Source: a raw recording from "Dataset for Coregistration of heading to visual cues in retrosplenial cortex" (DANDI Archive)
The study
The authors use two-photon calcium imaging in awake head-fixed mice to ask how retrosplenial cortex aligns the sense of heading with visual landmarks. The mouse stands in an air-floated circular chamber with wall cues; a motor turns the chamber and the mouse walks with the floor, so its heading relative to the cues changes while its head stays still. Local neurons, or axons from anterodorsal thalamus or higher visual areas, were imaged.

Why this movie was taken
It is one of many recordings, here with identical cues on opposite walls. Male mouse SKKS097 carries virally delivered GCaMP (6s in the file, 7b in the paper) in axons and boutons from higher visual areas AM/PM, imaged in retrosplenial cortex; brighter means more active. One greyscale panel, 1.82 µm per pixel (about 690 µm across). 180 frames, 0.3 s apart, each averaging 3 raw frames, with 2x2 binning, light smoothing and fixed contrast; no motion or bleaching correction. The clip is an excerpt (0 to 53.7 s). Chamber still 0.0 to 3.8 s, then turning at about 17 degrees/s from 3.9 s to the end; full turns completed at 24.2 and 44.6 s. Whether lights were on is not recorded.

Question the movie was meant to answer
Does activity of these axons vary with chamber rotation or with the mouse's heading relative to the cues, and if so, where and when?

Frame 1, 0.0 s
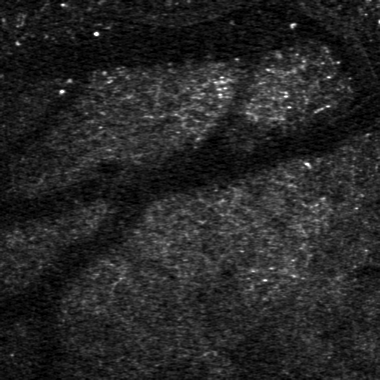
Axons from higher visual areas AM and PM run through retrosplenial cortex here and end in boutons, the small swellings where they pass visual signals to local neurons. Each action potential opens calcium channels in the bouton. GCaMP binds the incoming calcium and brightens, then dims over roughly a second, so it reports spiking smoothed in time. Retrosplenial cortex is thought to combine this visual input with head-direction signals from anterodorsal thalamus to anchor the sense of heading. Identical cues on opposite walls make a useful test: axons driven only by the view should respond similarly twice per turn, about every 10 s at this speed, whereas axons carrying a unique heading should respond once.

The chamber is still, so this is the pre-rotation state. Labelled neuropil fills the tissue between dark, branching bands, probably the shadows of surface blood vessels. The brightest boutons cluster in the two neighbouring patches flanking a narrow vessel, and one short bright line there is probably a stretch of axon. Elsewhere the neuropil is dimmer and more even. A few isolated bright spots lie in or beyond the dark bands and may be non-neuronal. One frame cannot separate calcium activity from strong GCaMP expression; only changes over time will.

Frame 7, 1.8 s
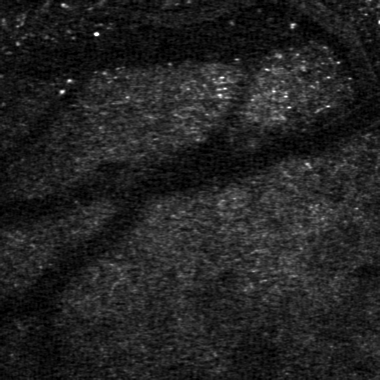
The axons are quieting slightly while the chamber is still, probably because calcium from spiking before the clip is being cleared from their boutons. The neuropil dims gradually in most patches over the 1.8 s. A short row of boutons in the large patch below the main vessel loses most of its brightness in the first second or so, and a bright bouton at that vessel's edge fades more slowly. Such decays fit GCaMP following falling calcium, but bleaching or a small change in focus could contribute: of two neighbouring spots beyond the neuropil, one dims while the other brightens, and faint lines within the vessel shadows become clearer.

The bouton cluster beside the narrow vessel and the short axon segment remain visible throughout. These boutons may therefore combine strong GCaMP expression with steady activity. With no rotation yet, this drift is a baseline against which any later rotation-linked response must be judged.

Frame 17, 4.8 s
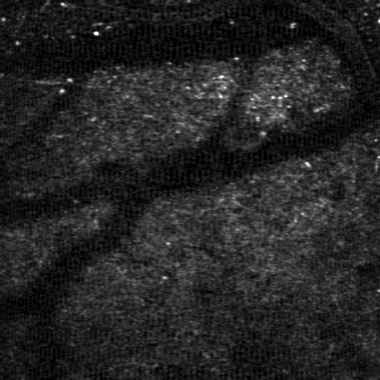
One axon probably fires while the chamber is still. From about 2 s a thin line lights up across the narrow vessel and into the right-hand patch, for some 130 µm, and it stays bright to 4.5 s while the neuropil around it goes on dimming. The tissue hardly moves sideways before 4.5 s, so calcium entry is the simplest reading, and neither rotation nor a changing view can have started it.

The axons as a population then become more active just after rotation begins. The neuropil has barely changed 0.3 s into the turn, yet by 4.8 s, after only about 15 degrees, it has gained a quarter to a third or more in all patches, including those below the main vessel. Visual motion sweeping past the mouse could drive AM and PM axons this way, as could arousal or walking. So small a turn cannot show heading tuning.

The tissue also jumps about 2 µm at 4.5 s, which suggests that the mouse itself moved. Several boutons along the right-hand patch's outer edge vanish and others appear, so single new boutons may only be newly in focus. A focus change explains the broad gain in diffuse brightness less well.

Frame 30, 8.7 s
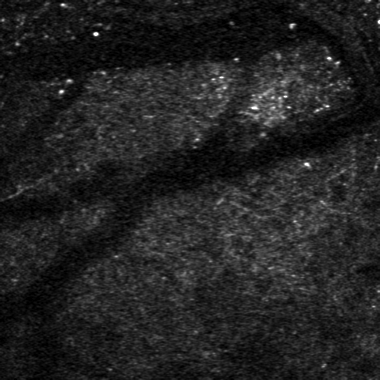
The axons' shared rise peaks at about 5.1 to 5.4 s, then decays everywhere except in the right-hand cluster. Neuropil in the far part of the left patch is back to its average by 8.7 s, and that below the main vessel has lost most of its gain, while the cluster holds its level. A shared early rise fits visual motion, arousal or walking, and its decay could reflect adaptation or settling. The cluster's axons may be more persistently driven.

Some single axons also brighten and fade at a pace that fits calcium. The process beside the isolated pair dims over about 1.5 s from 4.8 s. A thin axon at the left margin brightens gradually from about 5 s and is still climbing at 8.1 s, and a beaded process low in the field below the main vessel rises to 5.4 s and fades over the next 3 s. The tissue moves little sideways after 5.7 s, so focus is a weaker explanation for these graded changes. It may still account for the boutons that return along the right-hand patch's outer edge by about 7.5 s. The chamber has turned only about 80 degrees, too little to test whether responses repeat each half turn.

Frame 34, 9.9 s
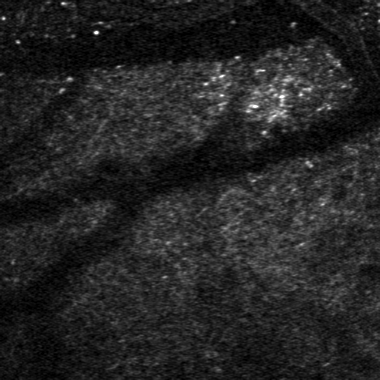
The axons of the right-hand cluster fire more as the heading passes about 85 to 100 degrees. Their diffuse neuropil begins to brighten at 9.0 s and has gained nearly a fifth by 9.9 s, while the far left patch gains about a tenth and the neuropil below the main vessel less. The gain starts before the largest tissue shift and spreads through the cluster rather than appearing only as new boutons, so it probably includes a real rise in calcium. Shared visual drive at this heading could produce it, as could arousal or movement.

The tissue then jumps about 3.5 µm at 9.6 s, perhaps from a step or postural adjustment. In that step a short chain of boutons appears in the cluster, the isolated bright spot below the main vessel dims and then looks double, and the pair left of the patches fades. These exchanges may be only motion and refocusing. The left-margin axon weakens more gradually, as calcium would. A view-driven response should recur near 20 s, and a unique-heading response near 30 s.

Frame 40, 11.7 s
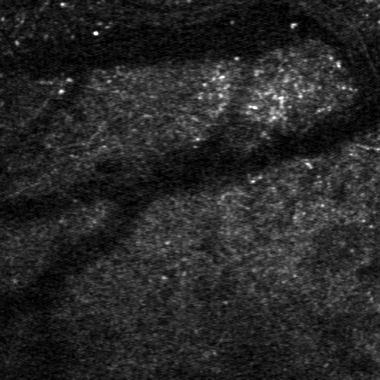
The axons of the right-hand cluster hold their highest level so far as the heading moves from about 100 to 135 degrees, and the rest of the field catches up. The cluster's neuropil forms a plateau from 9.9 to 11.7 s, roughly a fifth above its level at 8.7 s. Neuropil in the left patch next to the narrow vessel and below the main vessel gains another tenth or so, with its highest values near 11.7 s. So the rise did grow into a sustained, shared response. Since GCaMP would dim over a second or two without new spikes, firing is probably maintained. Visual drive at this heading, arousal or walking could each sustain it.

The tissue is also restless, jittering by 1 to 3 µm between frames, which fits a moving mouse. The isolated spot and the pair of boutons below the main vessel sharpen at 10.2 s, blur or double at 10.5 s, and sharpen again by 11.1 s, too reversible for separate calcium events. At 11.7 s a thin axon-like process appears abruptly at the right margin below the main vessel, while the line beside the isolated pair returns. Their joint appearance favours a focus shift for those two.

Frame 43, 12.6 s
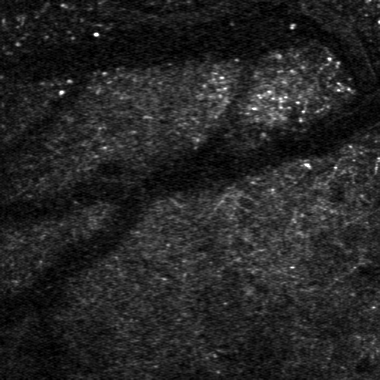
The tissue probably moves to a different depth here, bringing a partly different set of axons into view, so the new bright boutons need not be newly active. By 12.0 s the axon-like process at the right margin has faded and others have appeared below the main vessel: a branching one at its edge and a curved, beaded one nearer the margin. At the same time the right-hand cluster resolves into sharper points, and boutons emerge along its lower border by 12.3 s. Calcium entry could brighten some of these, and the branching process does peak at 12.3 s and dim by 12.6 s, but it does not readily explain so many exchanges in one 0.3 s step.

Unlike the reversible flicker near 10.5 s, most of this new pattern persists to 12.6 s, and the tissue now lies still, perhaps because the mouse has settled into another posture. The shared activity starts to fall as it settles: neuropil in the cluster loses about a tenth by 12.6 s, near a heading of 150 degrees. Any comparison half a turn later must check that the same boutons are in focus.

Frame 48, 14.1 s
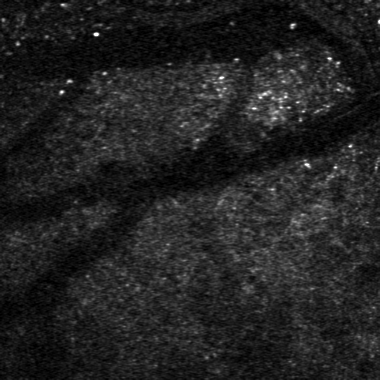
The axons quieten together as the heading moves from about 150 to 178 degrees, ending the shared rise that began near 9 s. Neuropil in the right-hand cluster loses about 15% between 12.6 and 14.1 s, the far left patch nearly as much, and the tissue below the main vessel about 10%. The fall is graded and the tissue lies almost still, so calcium clearing from the boutons explains it better than a focus change. Boutons of the cluster, including those along its lower border, remain crisp at 14.1 s, so some of their brightness reflects strong expression or continued spiking.

Single axons below the main vessel fade at a similar pace. The branching process dims in steps over about 1.5 s, and a small bouton further down fades over a second or so. The curved, beaded axon, which skirts a dark round gap, probably a cell body or small vessel, lasts to about 13.8 s before weakening. With the tissue this steady, waning calcium is the likelier reading for all three.

The cues now nearly match those at rotation onset. If the view drove the earlier rise, it should recur from about 15 s; if onset, arousal or walking did, it need not.

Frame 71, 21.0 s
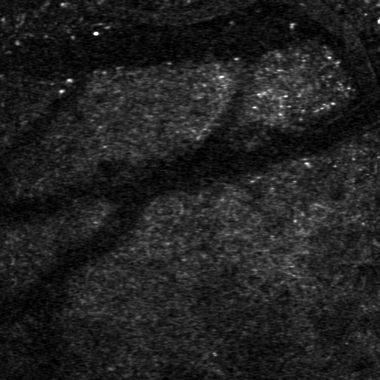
A few single axons fire just after the half turn, at about 14.1 s, while the population stays quiet. A beaded axon running roughly 140 µm down the left patch beside the narrow vessel lights up at 15.3 s, peaks near 16 s and fades by about 19 s. A short row of boutons along the right-hand patch's lower border brightens abruptly at 14.7 s and then dims only slowly, as if its axon kept firing. A beaded process at the edge of the neuropil below the main vessel also appears at about 15.3 s and is gone by 17.4 s. The tissue hardly moves sideways up to 18.3 s and neighbouring boutons stay put, so these are good candidates for calcium events.

The diffuse neuropil shows no surge when a view-driven repeat of the early rise was due, from about 15 s, nor near 20 s, when the rise at 9 to 10 s should have returned. It sinks slowly instead, by about 15% in the right-hand cluster. This favours onset, arousal or walking over a strong shared view response, though single axons could still be tuned.

The pair of boutons by the vessel edge fades and returns by 21.0 s, while a line emerges along the narrow vessel's left border, which suggests slow depth changes.

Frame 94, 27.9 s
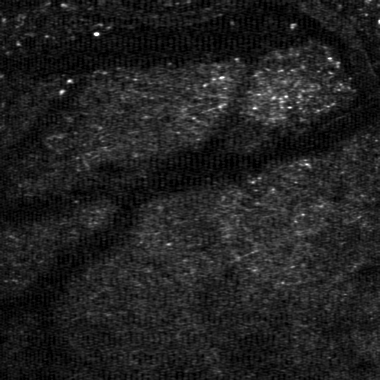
One long axon probably fires a burst just after the first full turn. A beaded line is faint at 24.3 s and complete at 24.6 s, running about 400 µm through the left patch, across the narrow vessel and into the right-hand patch. It falls to half by about 25.8 s and is gone by 27.6 s, a pace expected if GCaMP follows calcium clearance after spiking. It brightens together along its length while the tissue is steady sideways and nearby boutons stay in view, so focus is a weak explanation.

The burst comes at the end of a modest shared rise. The tissue jumps about 2 µm at 23.1 s, the neuropil gains roughly a tenth in most patches from 23.4 s, and it has sunk back by about 25 s. This order suggests that the mouse moved or became aroused, and the axon could have been recruited by that rather than by the view. The heading nearly matches rotation onset, yet no such axon stood out then or half a turn later; a repeat near 45 s would support heading tuning, and one near 34 to 35 s, view tuning.

The tissue jumps again at 27.6 s without a shared rise. Short lines left of the vessel at 27.9 s lie off the long axon's path and may be other axons.

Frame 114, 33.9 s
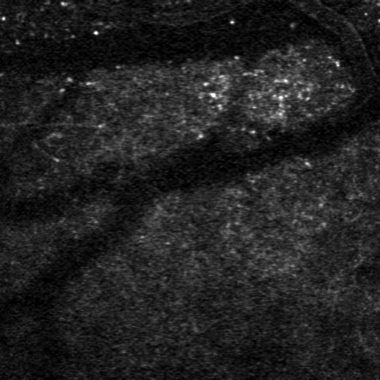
The axons undergo a shared rise at 31.5 to 31.8 s, probably linked to the mouse's own movement. The neuropil sinks to about its lowest level between 30 and 31.2 s. Just as the tissue makes a brief jump of about 2 µm, it gains a quarter in the right-hand cluster and about a sixth elsewhere within 0.6 s. The cluster falls back by 33 s, but the left patch stays bright to 33.9 s. The neuropil was dim near 30 s, when the rise at 9.0 to 9.9 s should have returned if tied to one heading. The new rise starts at about 130 degrees, where the first turn's response was ending. Arousal or walking therefore fits better than stable heading tuning.

Separate axons also brighten in the left patch. A short curved one near its outer end is bright from 33.0 s. From 33.3 s a straight axon appears, entering from the left margin and running almost 200 µm into the patch, with beads in line toward the narrow vessel. Tissue movement is small then, so both may be calcium events. The pair by the main vessel's edge fades, returns at 31.8 s and weakens again, so some single boutons remain ambiguous. The long axon from 24 s has not reappeared, but its half-turn window is only opening.

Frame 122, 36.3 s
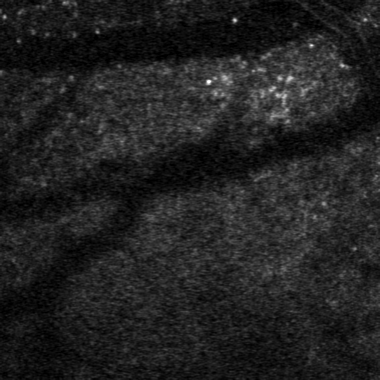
The axons flanking the narrow vessel quieten soon after the half turn, near 34.4 s, and the tissue then moves. Diffuse neuropil is highest in the left patch near 34.5 s. By 36.0 s it has lost about a tenth in both patches and below the main vessel, mostly before the large shift, so falling calcium is a likely cause. The straight axon that enters from the left margin stays bright to about 35.4 s, some two seconds after it appeared, while the curved one near it fades from 34.2 s.

At 36.0 to 36.3 s the tissue shifts by several micrometres. Many boutons soften or vanish on both sides of the vessel, together with the bright bouton below the main vessel, and the right-hand cluster takes on a smoother pattern. A postural adjustment or step could cause this. Diffuse brightness does not fall with the boutons at 36.3 s, which argues against widespread silencing.

The long axon from 24 s does not reappear from 33.9 to 35.4 s. That weakens view tuning for it, though an off-plane axon could be missed; its full-turn test remains near 45 s. The bright bouton left of the vessel at 36.3 s may be newly active or newly in focus.

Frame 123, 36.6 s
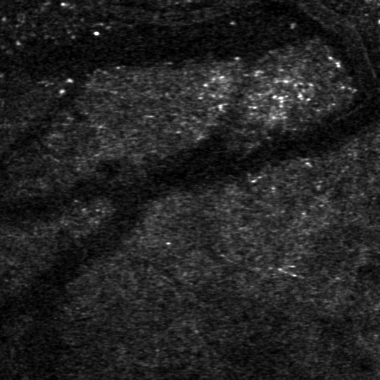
The boutons flanking the narrow vessel come back into view mainly because the tissue has returned close to its earlier position. Within 0.3 s, sharp boutons reappear on both sides of the vessel and along the right-hand patch's outer edge. The pair by the main vessel's edge, the isolated pair left of the patches and the lone bouton well below the main vessel return too. So many structures returning in one step, as the tissue shifts back, is the mark of refocusing after a brief step or postural adjustment.

The axons may also be more active. Diffuse neuropil gains nearly a tenth in the right-hand cluster and below the main vessel, and less in the far left patch. Refocusing could supply part of this, but diffuse brightness depends on focus less than sharp boutons do, and a shared gain just after movement would fit arousal or walking.

The bouton left of the vessel that stood out at 36.3 s is already much dimmer, so a focus change explains it better than spiking. A forked axon-like process, about 140 µm long, now stands out far below the main vessel. A burst could light it this quickly, though its timing leaves refocusing possible; a slow fade while neighbouring boutons stay sharp would favour calcium.

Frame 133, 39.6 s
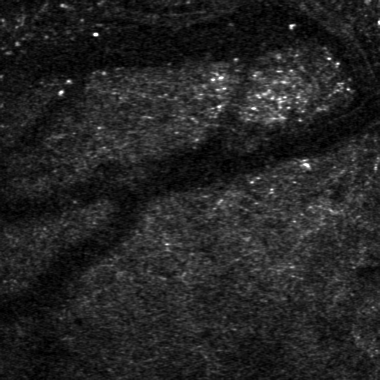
The axons flanking the narrow vessel show two brief shared rises as the heading moves from about 220 to 270 degrees, each just after the tissue moves. Neuropil in the right-hand cluster is raised at 36.9 s, sinks back by 37.8 s, and rises again to a higher level at 38.7 to 39.3 s. The second rise is weaker in the left patch and below the main vessel, and follows a shift of several micrometres at 38.4 to 39.0 s. Repeated coupling to movement points to walking, posture or arousal rather than heading.

The forked process far below the main vessel may have been a real burst. It dims from 37.2 s while boutons around the vessels stay sharp, and is nearly gone by 38.1 s, which fits calcium clearance. A second thin axon, roughly 200 µm long, crosses the left patch toward the narrow vessel, clearest from 36.9 to 38.1 s. It slopes differently from the long axon of 24 s, so it is not that one.

The pair by the main vessel's edge nearly vanishes at 38.7 s and returns by 39.0 s, which is probably refocusing. By 39.6 s boutons along the right-hand patch's outer border partly resemble the set seen near 12 s, roughly 130 degrees away in heading, so a revisited depth may contribute.

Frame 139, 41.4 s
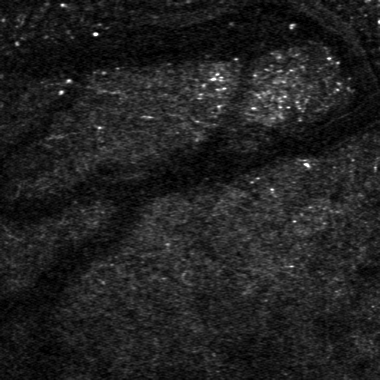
The axons settle together toward lower activity as the heading moves from about 270 to 304 degrees. Neuropil loses about 15% in the right-hand cluster and below the main vessel, and about a tenth in the far left patch, over 1.8 s. The decline is smooth and shared and the tissue barely moves sideways, so calcium clearing after the rise at 38.7 to 39.6 s is the likeliest cause. The mouse may simply have become still again.

Single structures fade within the same decline. The bouton row along the right-hand patch's lower outer border and the beaded segments below the main vessel dim gradually; the oblique segment at the vessel's edge is still faintly visible at 40.8 s and almost lost by 41.4 s. Boutons on both sides of the narrow vessel and the pair by the main vessel's edge stay fairly sharp, so a loss of focus explains little of the fade.

A few boutons sharpen at the right-hand cluster's lower edge, which may reflect a slow depth drift. Short axon-like segments become clearer in the left patch, but are too short to link to the long axon from 24 s, whose full-turn test is still about 3 s away.

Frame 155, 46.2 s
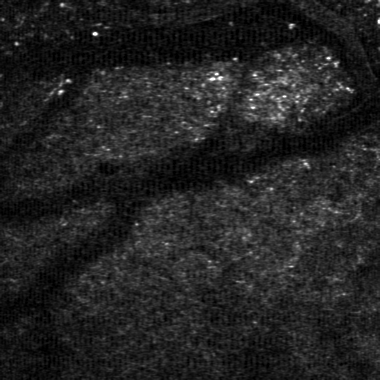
The long axon from 24 s fails its full-turn test, so its burst was probably not a simple response to heading. No line appears along its path from 43.8 to 46.2 s, around the turn's completion at 44.6 s, although an off-plane axon or a variable response remains possible. A short axon segment in the left patch is bright at 42.6 s and fades by about 44.4 s, as calcium clearance would produce.

The axons flanking the narrow vessel become modestly more active twice. Their neuropil gains about a tenth at 42.6 to 43.5 s and loses it by 44.1 s, then rises again from 45.6 s in all patches, reaching about 13% above its 45.3 s level by 46.2 s. The second rise comes about 30 degrees past the full turn, close to the heading of the first rise, but no such surge appeared one turn earlier. The first has no counterpart in the previous turn either. Arousal or walking therefore remains more plausible than tuning.

The tissue drifts by about 2 µm before the second rise: boutons by the main vessel's edge dim from 44.7 s while a process emerges beside the isolated pair. Some single-bouton changes may be focus.

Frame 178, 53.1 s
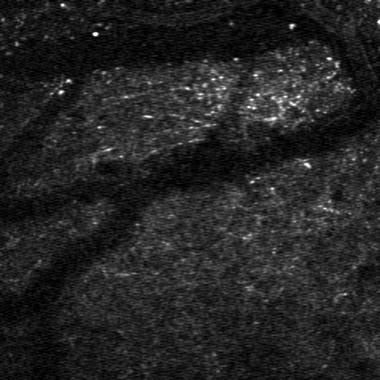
Several axons in the left patch become active late in this interval, together with a shared rise. The rise at 46.2 s lasts to about 46.8 s in the right-hand cluster and longer in the left patch, and the brightest bouton group left of the narrow vessel fades over about 2 s, consistent with calcium clearance. A small second rise ends by 50.1 s. From 51.3 s the neuropil flanking the vessel climbs again, to a peak near 52.8 s. From 51.6 s a beaded line lights for roughly 200 µm along the left patch's lower edge. Others follow within the patch and below the main vessel, and a segment brightens at the right-hand patch's lower border; all are still present at 53.1 s.

The chamber slowed briefly between 48 and 50 s, so the heading here is about 112 to 133 degrees. That matches the strong rise at 9.0 to 11.7 s, but one turn earlier, at 29 to 31 s, the same headings gave some of the lowest brightness of the recording. Activity was also low half a turn earlier, near 41.4 s. Neither heading nor view tuning is therefore consistent.

The tissue still shifts slightly, including a brief jump of about 2 µm at 52.2 s, after the lines had appeared, so movement or arousal could be driving these axons. None of the lines follows the path of the 24 s axon.

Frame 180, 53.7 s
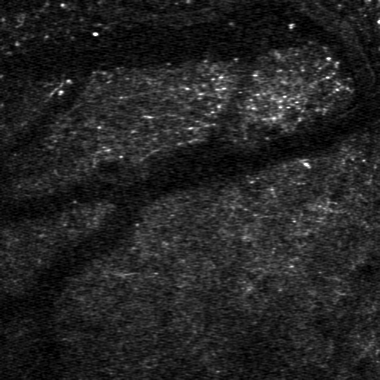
The axons active in the left patch begin to quieten as the heading moves from about 133 to 144 degrees. Neuropil on both sides of the narrow vessel loses several percent between 53.1 and 53.7 s. The segment near the left patch's lower left end dims stepwise, and the bright segment at the right-hand patch's lower border falls in the last frame. That pace fits GCaMP following calcium clearance after a burst. The lines within the patch and along its lower edge have lost little, so their axons may still be firing.

Focus probably explains the faster exchanges: by 53.4 s the short curved process far below the main vessel is lost, while the process beside the isolated pair sharpens and boutons line up toward the right-hand patch's outer end.

The excerpt ends after about 2.4 turns with no response clearly repeating every half or full turn. Bursts in single axons are plausible, and shared rises have tended to follow movement of the tissue. More turns, with walking and posture recorded, would be needed to separate heading tuning from the mouse's own behaviour.

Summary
Axons from AM and PM carry visual signals into retrosplenial cortex, where their boutons contact local neurons. Spikes admit calcium, GCaMP brightens, then dims over a second or two. With the chamber still (0 to 3.8 s), the neuropil dimmed steadily, yet one axon lit at about 2 s. Just after rotation began, neuropil brightened in every patch, peaking at 5.1 to 5.4 s. The strongest rise came at 9.0 to 11.7 s in the right-hand cluster and faded by 14 s. Smaller shared rises followed at 23.4, 31.5, 36.6, 38.7, 42.6, 45.6 and 51.3 s, mostly just after the tissue shifted by a few micrometres. Single axons gave clear candidate bursts: one left-patch axon at 15.3 to 18 s, one of about 400 µm at 24.6 s, a straight one at 33.3 to 35.4 s, a forked one at 36.6 s and several from 51.6 s. Movement also exchanged the boutons in focus, most clearly at 36.0 to 36.6 s.

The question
The movie answers this only partly. Activity rose with rotation onset, in all patches, but the tissue moved at the same moment, so walking or arousal may explain it. In two recordings from other mice the onset rise was strong; in another from this mouse it was small. No response repeated every half turn, as view tuning predicts, or every full turn, as unique-heading tuning predicts. The best heading candidate, 96 to 135 degrees, gave strong brightness in turn 1 (9.6 to 11.7 s), near the lowest of the recording in turn 2 (about 30 s) and a moderate rise in turn 3 (51.3 to 53.1 s). The long axon's burst at 24.6 s did not recur near 35 or 45 s, and the other traced long axons did not repeat in step with heading. Brightness was better predicted by movement: after 15 s, neuropil in the right-hand cluster rose 0.3 to 0.6 s after tissue shifts (correlation about 0.57). Weak or single-bouton tuning remains possible.

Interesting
1. Shared rises tended to follow tissue movement, across patches and for a second or more. The mouse's own behaviour may drive these visual axons, or brain motion may change the depth imaged. I favour a behavioural part, with moderate confidence: two recordings from other mice showed the same lag, but another from this mouse did not. Other cortical axons, cholinergic and noradrenergic, brighten at whisking and walking onset while a calcium-independent red label does not (PMC10238096). The same red control here, with walking and whisking recorded, would test it.

2. One axon lit along about 400 µm at 24.6 s, at the end of a modest shared rise, and fell to half in about 1.2 s. It may broadcast one burst to many retrosplenial sites. I am fairly confident it was calcium, since the tissue was steady, less that it was one axon. Denser volumetric imaging could trace it.

3. Bright boutons concentrated beside the narrow vessel from 0.0 to 53.7 s, and the right-hand cluster there varied most, rising by about half between 4 and 5.4 s. Input may be patchy, but uneven expression, depth or vessel shadowing could also produce this; confidence is low. Reconstructing labelled axons in cleared tissue, with a synaptic marker, would show true bouton density.

